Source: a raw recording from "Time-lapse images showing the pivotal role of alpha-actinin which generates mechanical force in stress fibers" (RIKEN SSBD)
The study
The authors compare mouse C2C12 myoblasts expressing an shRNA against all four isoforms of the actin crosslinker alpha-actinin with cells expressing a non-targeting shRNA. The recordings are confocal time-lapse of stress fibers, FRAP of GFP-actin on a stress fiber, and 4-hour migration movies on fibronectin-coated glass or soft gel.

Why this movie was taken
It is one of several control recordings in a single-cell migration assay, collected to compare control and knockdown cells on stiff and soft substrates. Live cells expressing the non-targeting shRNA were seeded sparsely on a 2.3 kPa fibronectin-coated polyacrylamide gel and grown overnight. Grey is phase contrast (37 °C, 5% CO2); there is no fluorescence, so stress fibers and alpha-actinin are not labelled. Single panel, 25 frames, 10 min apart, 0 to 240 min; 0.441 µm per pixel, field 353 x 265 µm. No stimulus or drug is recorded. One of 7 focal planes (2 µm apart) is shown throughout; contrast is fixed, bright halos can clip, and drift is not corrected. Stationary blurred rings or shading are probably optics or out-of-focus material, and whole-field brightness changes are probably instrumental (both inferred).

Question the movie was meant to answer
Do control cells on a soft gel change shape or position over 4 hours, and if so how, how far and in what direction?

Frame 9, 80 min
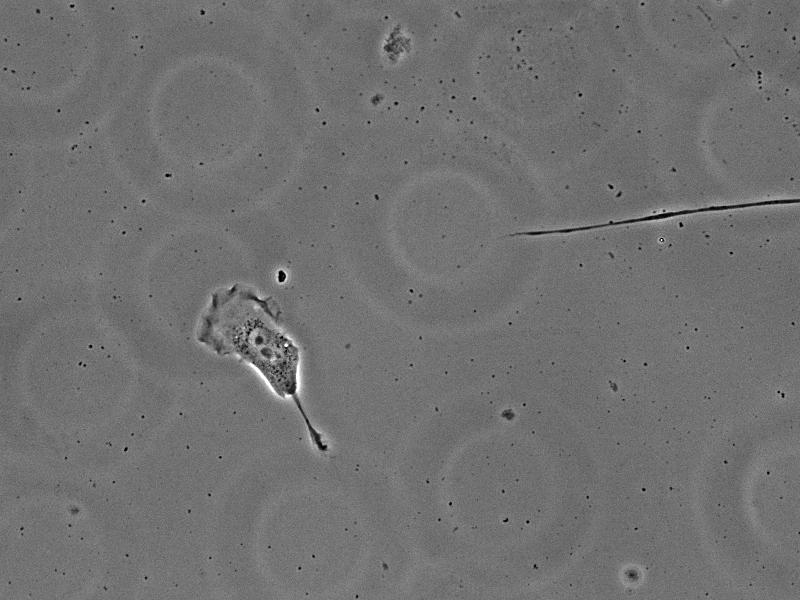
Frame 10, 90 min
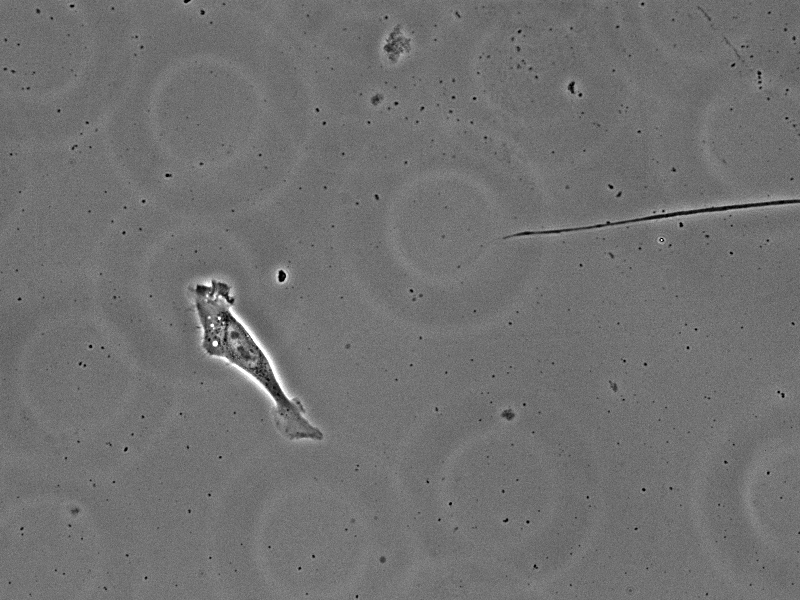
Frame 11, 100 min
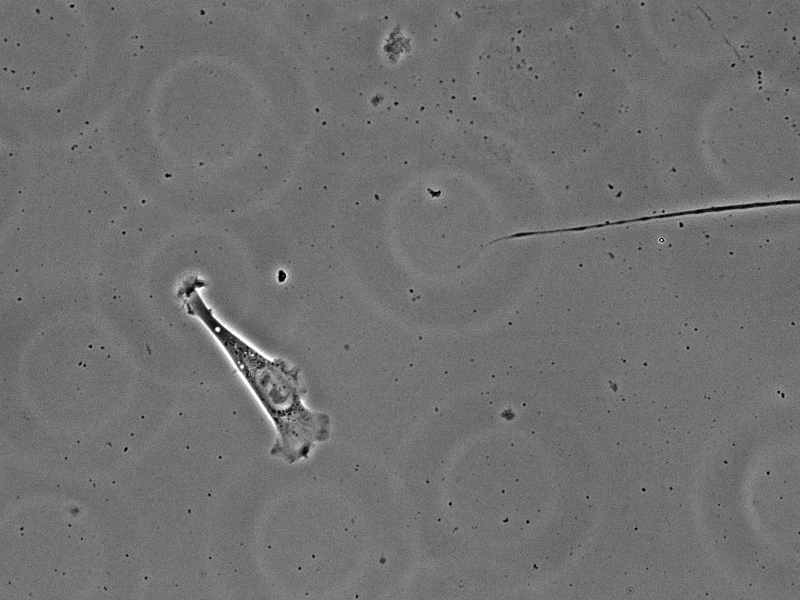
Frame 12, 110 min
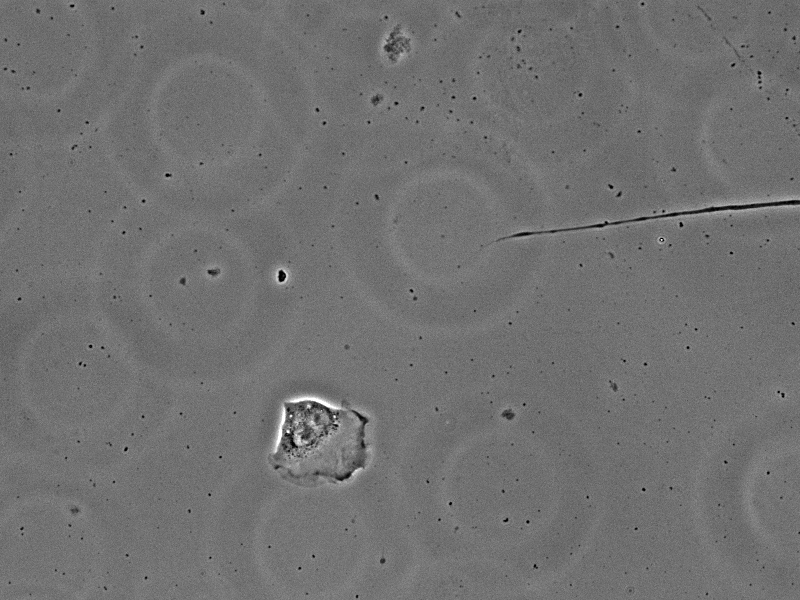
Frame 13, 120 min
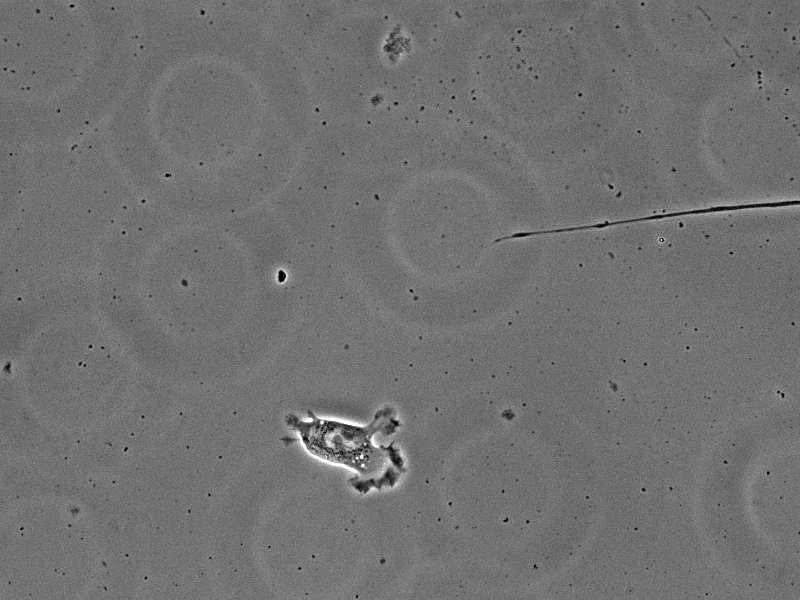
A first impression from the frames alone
Bright vacuoles become prominent about one frame after each major recoil. Frames: phase-bright vacuoles become larger or more numerous at 90 min after the 80-min recoil, at 120–130 min after the 110-min recoil, and at 180 min after the 170-min recoil. They also appear at 10 min after the side sheet has drawn in, and are scarce when the cell is stretched at 60–70 and 160 min. Established: in fibroblasts, release of stretch lowers membrane tension and can leave membrane reservoirs or vacuole-like dilations, and low tension can favour ruffling and macropinocytosis. Inference: vacuoles may store surface membrane and fluid after each collapse. The notes suggested ruffle-derived macropinosomes; the lag after recoil points to a mechanical trigger. Thickness and focus could also hide vacuoles in stretched cells.

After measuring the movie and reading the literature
Bright vacuoles after recoil in one muscle cell
In one crawling mouse muscle precursor cell, bright round bodies were fewest when it was longest and became much more numerous within 10 minutes of two of its three recoils, and 20-30 minutes after the other, but whether recoil, ruffling or visibility is the cause was not tested.

What fails or is missing comes first. The exact claim, vacuoles one frame after each recoil, holds for 2 of 3 recoils in one cell. Seven-plane counting, tracer uptake and a tension test cannot be made from this single-plane phase movie. My only automatic ruffle measure ran opposite to my reading. The blob detector gives up to 7 hits per frame in a sister movie where I see no vacuole clusters, so small counts mean little.

What is seen: a control myoblast on soft gel alternates between long and compact shapes. Round bright bodies are fewest when it is longest (2 and 1 at 60-70 min). After the 80-min recoil the count goes 1, 5, 13 and after the 170-min recoil 4, 10, 16; after the 110-min recoil it goes 6, 7, 8, then 12 and 14 at 130-140 min. Values of 12-16 exceed the detector floor and the bodies are obvious by eye. Length correlates with the count best ten minutes later (rho -0.79; -0.62 at zero lag), in one strongly autocorrelated record. Bodies are also present at 10-20 min while the cell lengthens, and remain numerous for an hour after 180 min.

Elsewhere, a cell in 0207_1 shortened and showed spots one frame later, but its earlier tail loss and a tail release in 0207_2 had no clear burst. That is 3 of 6 recoil-like events overall. A ruffling daughter cell gained a cluster without a stretched-cell recoil, although it had just divided.

Could the data form produce it? There is no projection or averaging, but one of seven planes is kept, contrast is fixed and halos clip. Granule contrast fell during the first burst (46.4 to 38.4), against a focus effect, yet rose during the third (39.8 to 46.6), so better visibility is possible there. Debris sharpness declined slowly while late counts rose.

Cause is inferred. Bodies lie behind ruffling margins by eye, so ruffle-derived macropinosomes are my preferred reading, about 60%; a recoil trigger is about 25% and may act upstream. Passive dilations are less likely because they form almost at once and resorb within minutes (PMC4490354), though I tracked no single vacuole.

The nearest paper opened, PMC6518962, already shows that stretch and relaxation produce dextran-filled macropinosomes in C2C12 myotubes. What remains new is only a possible unforced version in one migrating myoblast. The source paper was not readable; the record does not mention it.

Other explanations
1. Recoil lowers membrane tension and triggers ruffling or uptake (about 25% as a real cause; it would act upstream of the best explanation, so the two are not exclusive). For: 2 of 3 recoils at one frame in the main cell, best correlation at +10 min, 1 similar case in 0207_1. Against: only 3 of 6 recoil-like events overall, late at the second recoil, bodies at 10-20 min without a recorded recoil, counts high for an hour. Tension was not measured.
2. Visibility: thickness, focus or halo hides bodies in thin stretched cells (about 25% as main cause). For: single plane, lag-0 correlation, dark-granule contrast rises with the third burst (39.8 to 46.6), rho 0.37. Against: contrast falls during the first burst (46.4 to 38.4); compact frame 110 min has few bodies with contrast 42.9; bright bodies are visible in the thin arm at 100 min.
3. Passive vacuole-like dilations or reservoirs (about 5%). PMC4490354: almost instantaneous, resorbed in minutes, at the cell-substrate interface; though it does report dilations on polyacrylamide gels after 3 min of stretch and release. Here bodies rise over 10-30 min and counts stay high for an hour; individual bodies were not tracked, so their lifetime is unknown.
4. Slow rise over time or imaging stress (about 10%). For: richest frames are late. Against: relation holds in frames 1-17.

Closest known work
Nearest: PMC6518962 (opened, passages). C2C12-derived myotubes form dextran-filled macropinosomes after 2 min stretch and 2 min relaxation, or an osmotic tension swing, with PLD2 and phosphatidic acid. Same: lineage, stretch then release, vacuoles. Differs: differentiated myotubes, imposed stretch, minutes, tracer-proved. What is left as new here: only that a similar sequence may occur in an undifferentiated myoblast during its own crawling, in one cell and without a tracer.
PMC4490354 (opened, passages): stretch release or osmotic change makes reservoirs and vacuole-like dilations in fibroblasts, including on polyacrylamide gel. Differs: instant, passive, basal, resorbed in minutes.
PMC4689489 (abstract only): macropinosomes from closing ruffles in embryonic fibroblasts after growth factor.
PMC9012786 (abstract only): Piezo1 agonist inhibits ruffling and macropinocytosis.
PMC6863396 (abstract only): low rear tension forms caveolae and drives rear retraction.
PMC4900667 (abstract only): tension limits actin assembly via PLD2 and mTORC2 in neutrophils.

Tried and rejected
Strict one-frame lag for all recoils: failed for 1 of 3. Automatic ruffle index: ran against my reading (rho -0.53 and -0.79); set aside as contaminated by thin arms, so ruffling has no valid measurement. Focus as sole explanation: not supported for the first burst, not excluded for the third. Late trend only: relation persists in frames 1-17. Counts in other movies: multi-cell windows, no contrast matching, floor up to 7 in 0207_7 and up to 10 in a multi-cell 0207_1 window, so read only with the images. Correction: my first version said the highest dark-granule contrast was not at vacuole-rich frames; the highest, 48.5, is at 190 min, a vacuole-rich frame. It also called the movie drift-free, which I had not measured. Not runnable from this file: seven-plane counts, tracer uptake, tension, inhibitors. Not done: blind ruffle scoring and tracking of single vacuoles.

